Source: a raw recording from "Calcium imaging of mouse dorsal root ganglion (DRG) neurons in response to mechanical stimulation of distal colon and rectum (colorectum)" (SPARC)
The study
The authors record from mouse dorsal root ganglia (DRG) still connected to the colorectum ex vivo, to characterise how colorectal sensory neurons respond to mechanical and chemical stimuli and where they lie in thoracolumbar and lumbosacral ganglia.

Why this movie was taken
It is one of many recordings made to find neurons driven by mechanical stimulation. It shows the L2 ganglion of mouse 20201008 (saline group) during graded colorectal distension (steps from 15 to 60 mmHg, read from the file name). "Lyr2" probably means a second focal layer. VGLUT2 sensory neurons express GCaMP6f (brighter when calcium rises); only a small share of a ganglion's neurons serve the colon. Widefield. Left: fluorescence, reduced in size. Right: the same field aligned, showing each spot's rise over baseline relative to its surroundings (black none, white 7%), lightly smoothed; it hides field-wide changes, and focus shifts, movement, debris or dust can light it up. 175 frames, one in 7 of 1225, so brief events can be missed. No time stamps, stimulus onset times or scale; complete recordings of this series last about 30 to 35 s. Not selected for its content; it may be uneventful.

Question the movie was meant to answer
Do any neurons in this ganglion change calcium during colorectal distension, and if so which, when and for how long?

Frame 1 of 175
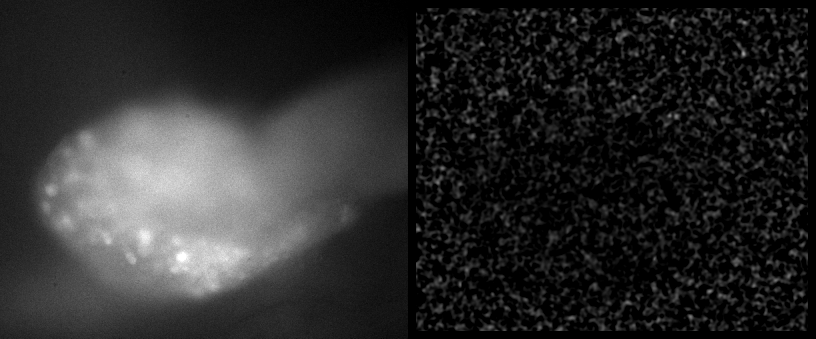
The L2 dorsal root ganglion houses the cell bodies of sensory neurons, each sending one axon branch to the periphery and another to the spinal cord. A few of them reach the colorectum, in other work largely through the lumbar splanchnic nerves. When distension stretches their endings, mechanically gated channels depolarise them, and spikes that invade the soma open voltage-gated calcium channels. GCaMP6f in VGLUT2 neurons then brightens, typically rising within a fraction of a second and fading over about a second once firing stops. Pressure steps from 15 to 60 mmHg span mild filling to noxious stretch, so the threshold and duration of a response could separate low- from high-threshold afferents, and adapting from sustained ones.

The ganglion now appears quiet: the change map holds only fine speckle, with no soma-sized rise. Resolved cell bodies crowd one flank and the rounded end away from the nerve or root trunk, while the centre is a diffuse glow, probably from out-of-focus neurons and axons, where a weak response could be missed. The few brightest somata need not be firing; high GCaMP expression, raised resting calcium or autofluorescence would look the same. Whether distension has begun cannot be told.

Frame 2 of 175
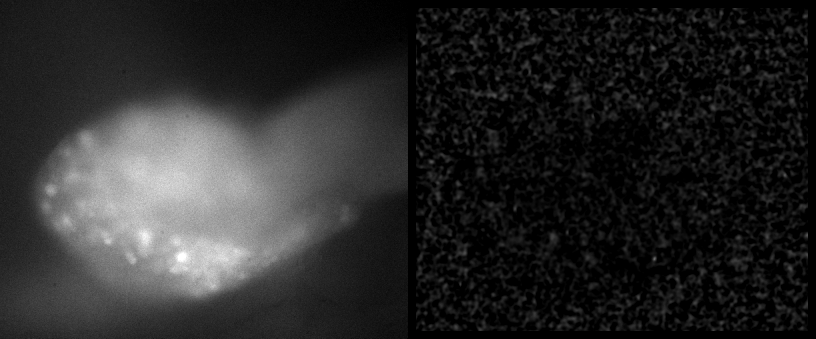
The ganglion stays quiet over this interval, roughly 0.2 s if the recording runs its usual 30 to 35 s. No neuron brightens above its surroundings: the change map keeps only fine speckle, slightly fainter than before and no stronger over the resolved cell bodies than over the empty bath, so it is camera noise rather than calcium. The brightest somata along the flank hold the same intensity, which fits steady GCaMP6f expression or resting calcium rather than a burst caught in progress, though two samples cannot settle that.

A strong burst would probably lift GCaMP6f within such an interval and leave a tail lasting several samples, so vigorous firing among the in-focus neurons is unlikely here. One or two spikes could still be lost in the noise. The silence says nothing yet about mechanosensitivity, because the colorectum may not have been distended.

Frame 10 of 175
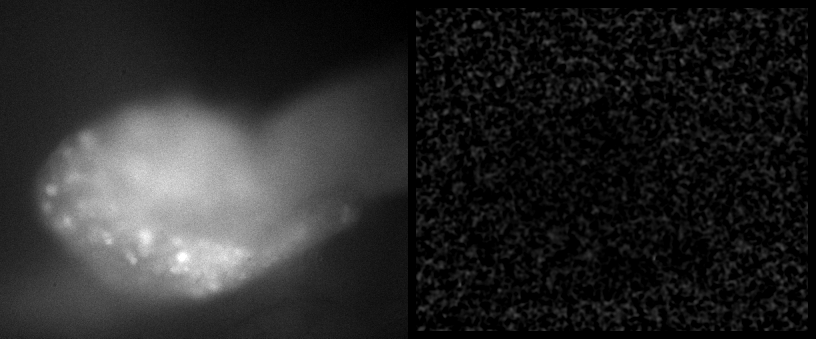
The ganglion's resolved neurons stay at rest through roughly another 1.5 s, but the ganglion itself begins to move at the end of the interval. From about frame 8 the cell bodies slide together toward the nerve or root trunk, by about a twentieth of a soma width so far. Recordings of two other focal layers of this ganglion start the same slide at the same point, so it is probably set off by the distension protocol rather than by drift: a filling colorectum would pull on the ganglion through the nerve.

No soma shows a rise that builds or persists, and the change map holds only speckle that reshuffles from sample to sample, weakest over the ganglion and strongest over the dim bath, as photon and camera noise would be.

The brightest somata along the flank keep their intensity for about as long as GCaMP6f takes to recover in these somata, 1 to 2 s (PMC6513768). This begins to weaken the idea that they were caught in the tail of a burst, although steady tonic firing would also look flat. Spontaneous bursting is not evident, as expected for most uninjured sensory neurons.

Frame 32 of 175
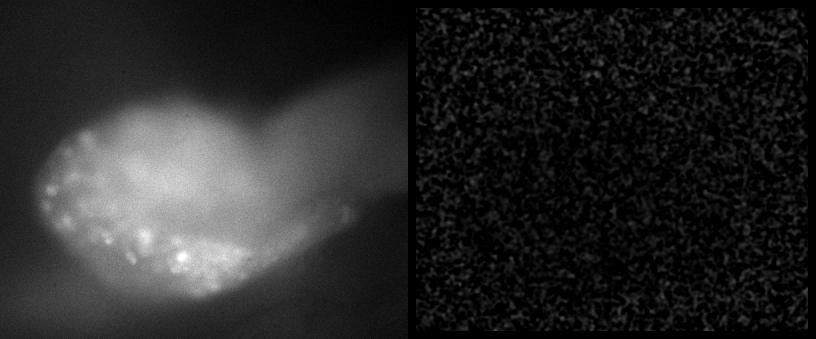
The colorectum is probably being held at its first pressure step, yet the ganglion's resolved neurons remain at rest for roughly another 4 s. The sign of the stimulus is mechanical: the cell bodies finish sliding together toward the nerve or root trunk, about a tenth of a soma width in all, stay there, and spring most of the way back at the last sample. The displaced period lasts about 4 to 5 s, close to the 5 s steps this preparation has been given in published work (PMC6513768), and two other focal layers of the ganglion move at the same moments. If so, this was the 15 mmHg step, although no pressure trace confirms it.

No soma along the flank or at the rounded end brightens and then fades. The change map shows only reshuffling speckle, strongest beyond the cell-body region. The movement is too small to hide a strong transient, and the cells stay sharp.

In other work low-threshold muscular afferents already fire at 15 mmHg. Their silence here suggests that no such afferent has a resolved soma in this layer. High-threshold endings would still be below threshold, so the neurons cannot be called mechanically insensitive.

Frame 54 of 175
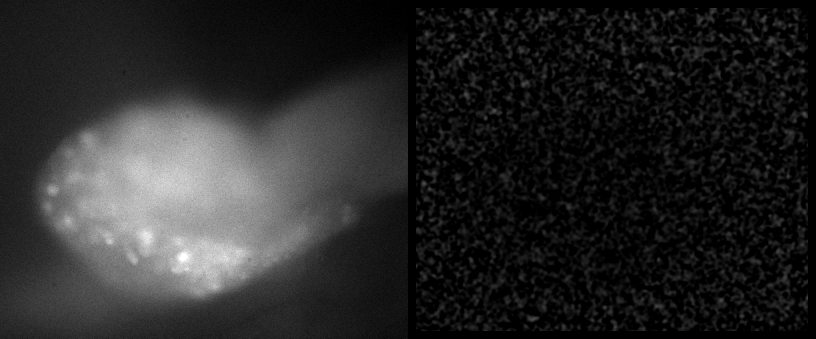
The ganglion passes through a rest and into what is probably the second pressure step, and its resolved neurons stay silent through both. It stays near its resting position for about 1.7 s, then at frame 41 jumps toward the nerve or root trunk within a sample or two, again by about a tenth of a soma width, and is still held there. Two other focal layers of the ganglion jump at the same point, so the pull is locked to the protocol.

No soma brightens at the jump or during the hold, so neither a brief rapidly adapting burst nor sustained firing is evident. The largest flicker lies over the dim nerve or root trunk and the bath beside it, away from the resolved cell bodies, so it is noise rather than conducted activity.

If the steps run in order, this one is 30 mmHg. Above about 20 mmHg distension counts as noxious for mice, and high-threshold muscular afferents begin to respond (PMC6513768). Silence at the start of this step therefore begins to count against them too, at least among the cells in focus. That is plausible given how few neurons here serve the colon.

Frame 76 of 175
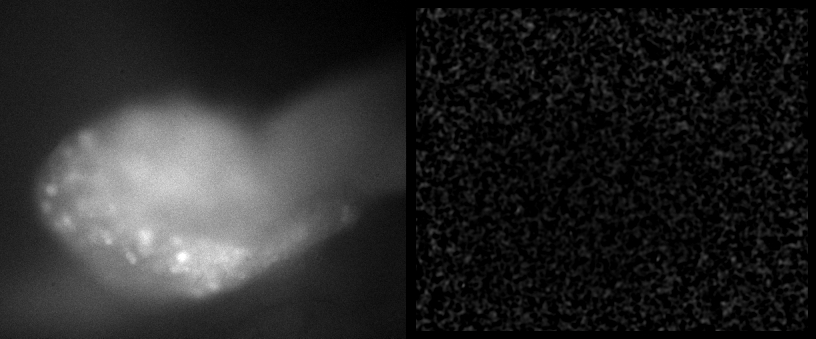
The probable second pressure step ends and a third begins, and the ganglion's resolved neurons stay at rest throughout, with about 13 to 15 s now passed. The ganglion is held toward the nerve or root trunk until frame 64, springs back at frame 65, rests for about 1.5 s, and from frame 73 is pulled again. This pull, about a seventh of a soma width, is the largest so far, as expected if the colorectum is now filled to about 45 mmHg. Two other focal layers of the ganglion move at the same samples.

No soma along the flank or at the rounded end brightens during the hold, at release or at the new onset. Pinpoint flickers, one beside the flank cells, are far smaller than a soma and are probably camera or dust defects.

The 4 to 5 s hold should have produced a summed GCaMP6f rise in any stretch afferent firing steadily. Its absence leaves fewer candidates: high-threshold afferents still to be recruited, or responders in another layer. In other work muscular stretch afferents are rare in the splanchnic supply, about 6% of its afferents (PMC6288476), so even colonic neurons here might stay silent.

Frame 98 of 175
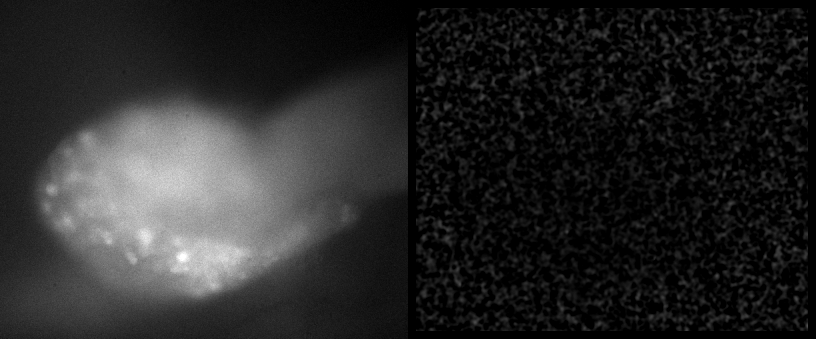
The ganglion is held through the probable third pressure step and released, and its resolved neurons still show no convincing calcium response, with a little over half the recording (about 17 to 20 s) passed. It stays pulled toward the nerve or root trunk until about frame 96 and is back by frame 98. The pull therefore lasted between 4 and 5 s, like the earlier ones.

The flank somata keep their outlines, and none shows a soma-sized rise in the change map that lasts across samples. A pinpoint beside the flank cells keeps recurring while the ganglion is displaced, and another appears in the bath, where there are no neurons. Both fit camera or dust defects that no longer line up with their baseline once the tissue has moved.

Some outermost bodies at the flank's margin brighten by about 1% while the ganglion is displaced. Movement at the tissue edge is the likelier cause, since all three focal layers do the same.

If this step was 45 mmHg, sustained low-threshold stretch afferents in this layer are unlikely, because their firing should accumulate as a larger GCaMP6f rise. High-threshold afferents would have to need stronger stretch still.

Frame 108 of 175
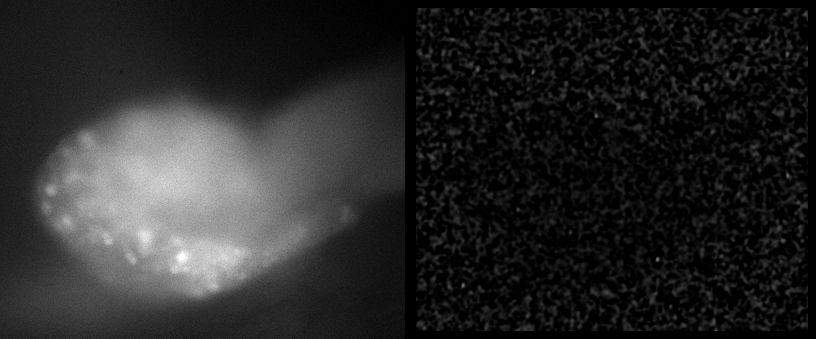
The strongest pull on the ganglion yet begins at the end of this interval, and its resolved neurons show no response at onset. After resting for about 1.5 s, the ganglion jumps toward the nerve or root trunk at frame 106 by nearly a quarter of a soma width, within one sample. If the pressure steps run in order this is 60 mmHg, and the graded series of pulls, each larger than or about equal to the last, fits traction passed along the nerve from a more and more distended colorectum. Bath flow or drift would not be expected to step in this way, and two other focal layers of the ganglion jump at the same sample. Without a pressure trace the assignment remains an inference.

Several pinpoints appear in the change map together with the jump, over ganglion and bath alike. They are far smaller than cell bodies, so they are probably fixed camera or dust defects moved off their baseline positions by the realignment.

The somata stay sharp, so lost focus is unlikely to be masking a strong response. No flank or rounded-end soma shows the fast rise that a burst at the onset of noxious stretch should give.

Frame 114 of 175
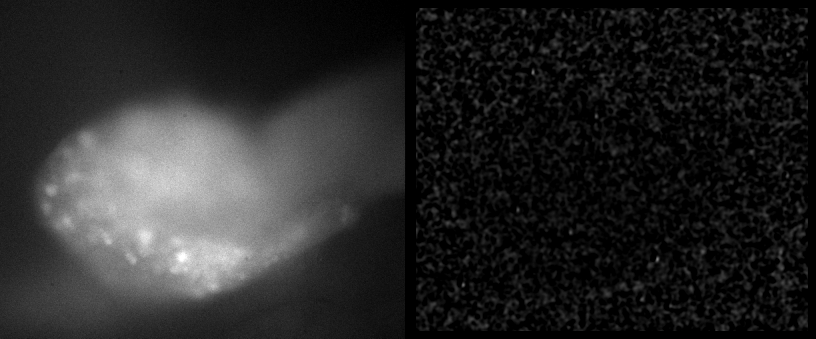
The ganglion is held at its greatest displacement, probably during the 60 mmHg step, and its resolved neurons show no convincing calcium response over about another second. The flank and rounded-end somata keep their outlines, and none carries a rise of several per cent, although a sustained noxious stretch should drive high-threshold afferents hardest now.

The margin of the flank does brighten by roughly 1 to 2%, most over one or two of its outermost bodies, for as long as the ganglion is displaced. Other focal layers of the ganglion brighten along the same border, so tilt or movement of the tissue edge is likelier than firing. A weak response in a marginal cell cannot be excluded.

A faint patch where the nerve or root trunk meets the bath lasts about four samples, then sinks back into the speckle. It is ragged, barely above noise and away from any resolved soma, so edge movement or passing debris is likelier than a deep neuron.

The pinpoints persist at the same places over ganglion and bath, as displaced defects would while the pull is held.

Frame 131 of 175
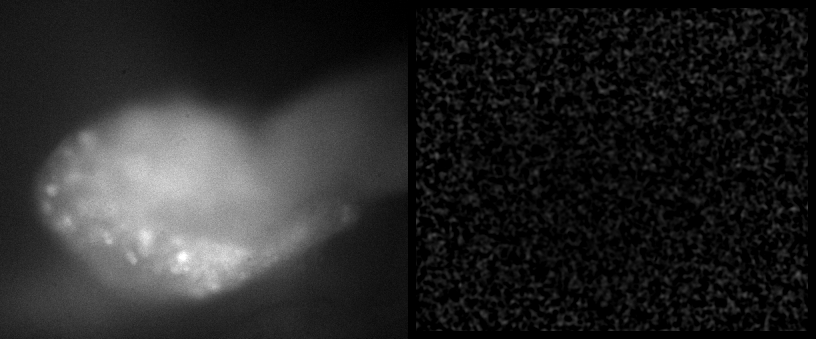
The probable 60 mmHg step ends, and no resolved neuron in the ganglion has shown a convincing calcium response, with about three-quarters of the recording passed. The ganglion stays pulled toward the nerve or root trunk until frame 129 and springs most of the way back by frame 131, so the pull lasted about 4 to 5 s, as long as each of the three before it. Four such pulls of graded size match four graded distensions far better than slow drift would.

Along the flank's outer margin, two or so soma-like bodies and the border around them stay 1 to 2% brighter until the release and then fall back with the tissue. The same border does this in other focal layers, and it also did so more weakly at the smaller pulls. A graded calcium response would follow pressure too, but brightening of a whole edge in all layers fits tilt or edge movement better.

The pinpoints vanish with the release, as displaced defects should.

If the top pressure has now been applied, high-threshold stretch afferents are also unlikely among the resolved neurons, although weak or out-of-focus responses could still be missed.

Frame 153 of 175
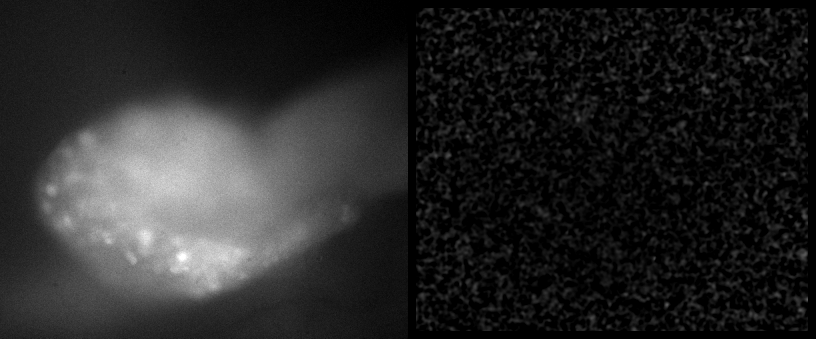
The ganglion is back near its resting position after four probable distensions, and its resolved neurons stay quiet for roughly another 4 s, so neither the release nor the recovery sets off firing that can be detected. The flank and rounded-end somata keep their intensity and outlines, and no soma-sized rise lasts across samples. No further pull occurs, which fits a staircase that has finished.

A faint, ragged cluster appears over the diffuse upper part of the ganglion only at the end of the interval. It barely exceeds the speckle, so a deep neuron starting to fire is possible but unsupported unless the cluster persists.

Some colonic neurons here could still be mechanically insensitive. In other work about 33% of splanchnic and 23% of pelvic colorectal afferents in mice ignore mechanical stimuli until inflammatory mediators sensitise some of them (PMC6288476), and this saline animal is probably an unsensitised control. Most of the visible neurons, however, probably serve other tissues and would not be stretched at all: tracing from the mouse distal colon labels mainly L6, with far fewer cells in S1 and T13 to L1 (PMC11263295).

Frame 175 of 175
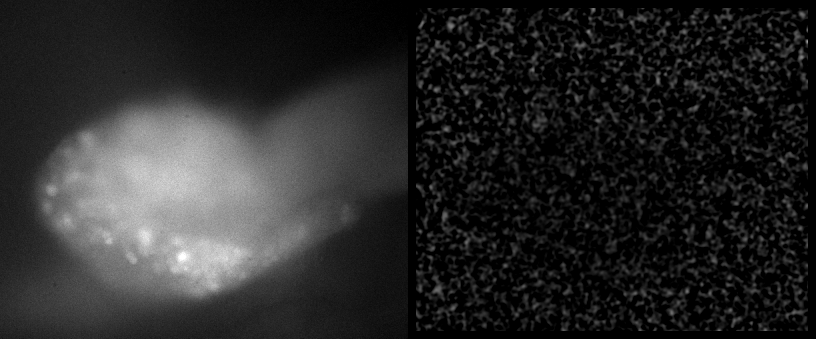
The ganglion's resolved neurons stay at rest to the end of the recording, so none of them shows a convincing calcium response in the sampled frames. The faint cluster over the diffuse upper ganglion is gone within about four samples and barely exceeds noise, so it is more likely noise than a deep neuron starting to fire. The speckle strengthens in the last frame, but over bath and ganglion alike, so it is probably less averaging at the end of the recording rather than a late wave of firing.

The ganglion makes no further pull and ends close to where it rested between the earlier ones. If those four pulls were the 15 to 60 mmHg steps, a colonic afferent firing vigorously and in focus here should have shown a GCaMP6f rise during at least one of them. Single spikes usually lift GCaMP6f by more than 3% in these somata (PMC6513768), about the size that would stand out here. The simplest reading is that this layer holds few or no stretch-driven colonic neurons. Weak responses, responders at other depths and mechanically insensitive colonic afferents remain possible, and without responders no cell can be assigned a threshold.

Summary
The L2 ganglion holds sensory cell bodies whose peripheral axons serve many tissues, a few of them the colorectum. Stretch that makes a colonic ending fire should send spikes into its soma, open calcium channels and brighten GCaMP6f for a second or longer. No resolved neuron convincingly did this in the sampled frames. Times assume a 30 to 35 s recording.

The ganglion itself reported the stimulus. It was pulled toward the nerve or root trunk four times, in about frames 8 to 31, 41 to 64, 73 to 97 and 106 to 129, each for 4 to 5 s with rests of about 1.5 s. The pulls measured about a tenth, a tenth, a seventh and nearly a quarter of a soma width. Two other focal layers of the ganglion moved at the same frames, so these are probably the 15, 30, 45 and 60 mmHg steps. Pinpoints in the change map came and went with the larger pulls over tissue and bath alike, as displaced camera or dust defects would. The flank's margin brightened by up to about 2% with the pulls, most likely from edge movement. Faint patches near frames 110 and 153 faded without following any resolved soma. Otherwise the neurons only dimmed slowly, by about 3 to 4%, as bleaching would cause.

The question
No neuron showed a convincing calcium change, so there is no responder, onset or duration to report. The movie answers the question in part, and more firmly once the pulls are used to time the steps. A 3% transient in a resolved soma would nearly always have stood out, and in a T13 ganglion from another saline mouse a soma-sized rise of about 3 to 4% is plain. Vigorous firing at any step is therefore unlikely in the in-focus somata. The one candidate is a pair of soma-like bodies at the flank's margin, 1 to 2% brighter during the last pull. They rise and fall close to the movement, and the same border brightens in all three layers, so they do not count as responders. The movie cannot show that these neurons are insensitive to distension: the step pressures are inferred, few of the neurons probably serve the colon (tracing finds its neurons mainly in L6, with far fewer in S1 and T13 to L1; PMC11263295), and the diffuse centre may hide deeper cells. A slight field-wide rise during the last two pulls was larger over the bath than over the ganglion, so it is not a ganglion-wide calcium response.

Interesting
1. The ganglion moved in four graded steps. A distending colorectum probably tugs on it through the nerve, which would give each recording a built-in stimulus marker. Confidence is high that the movement is locked to the protocol, because it repeats across recordings, and moderate that traction is the cause. Align displacement with the pressure trace, and repeat with the nerve pinned or the colon undistended.

2. Soma-like bodies at the flank's margin brightened in proportion to the pulls. Tilt or edge movement is the likelier cause, but a weak graded calcium response would look similar. A calcium-independent second label, or nerve block with the pull intact, would separate them.

3. A few somata stayed much brighter than their neighbours. They could differ in GCaMP6f expression, resting calcium or autofluorescence. The brightest is clipped in the fluorescence display, so its steadiness rests on the change map alone. Compare them in calcium-free bath, after an ionophore, and in GCaMP-negative ganglia, then stain for subtype markers.

4. Small soma-like bodies continue from the flank along the edge of the nerve or root trunk. Some sensory neurons may lie outside the main cluster, where focal surveys could miss them. Confidence is moderate to low, because focus and tissue shape affect what is resolved. Optical clearing with neuronal staining and retrograde label from the colon would show whether they are neurons and whether any serve it.

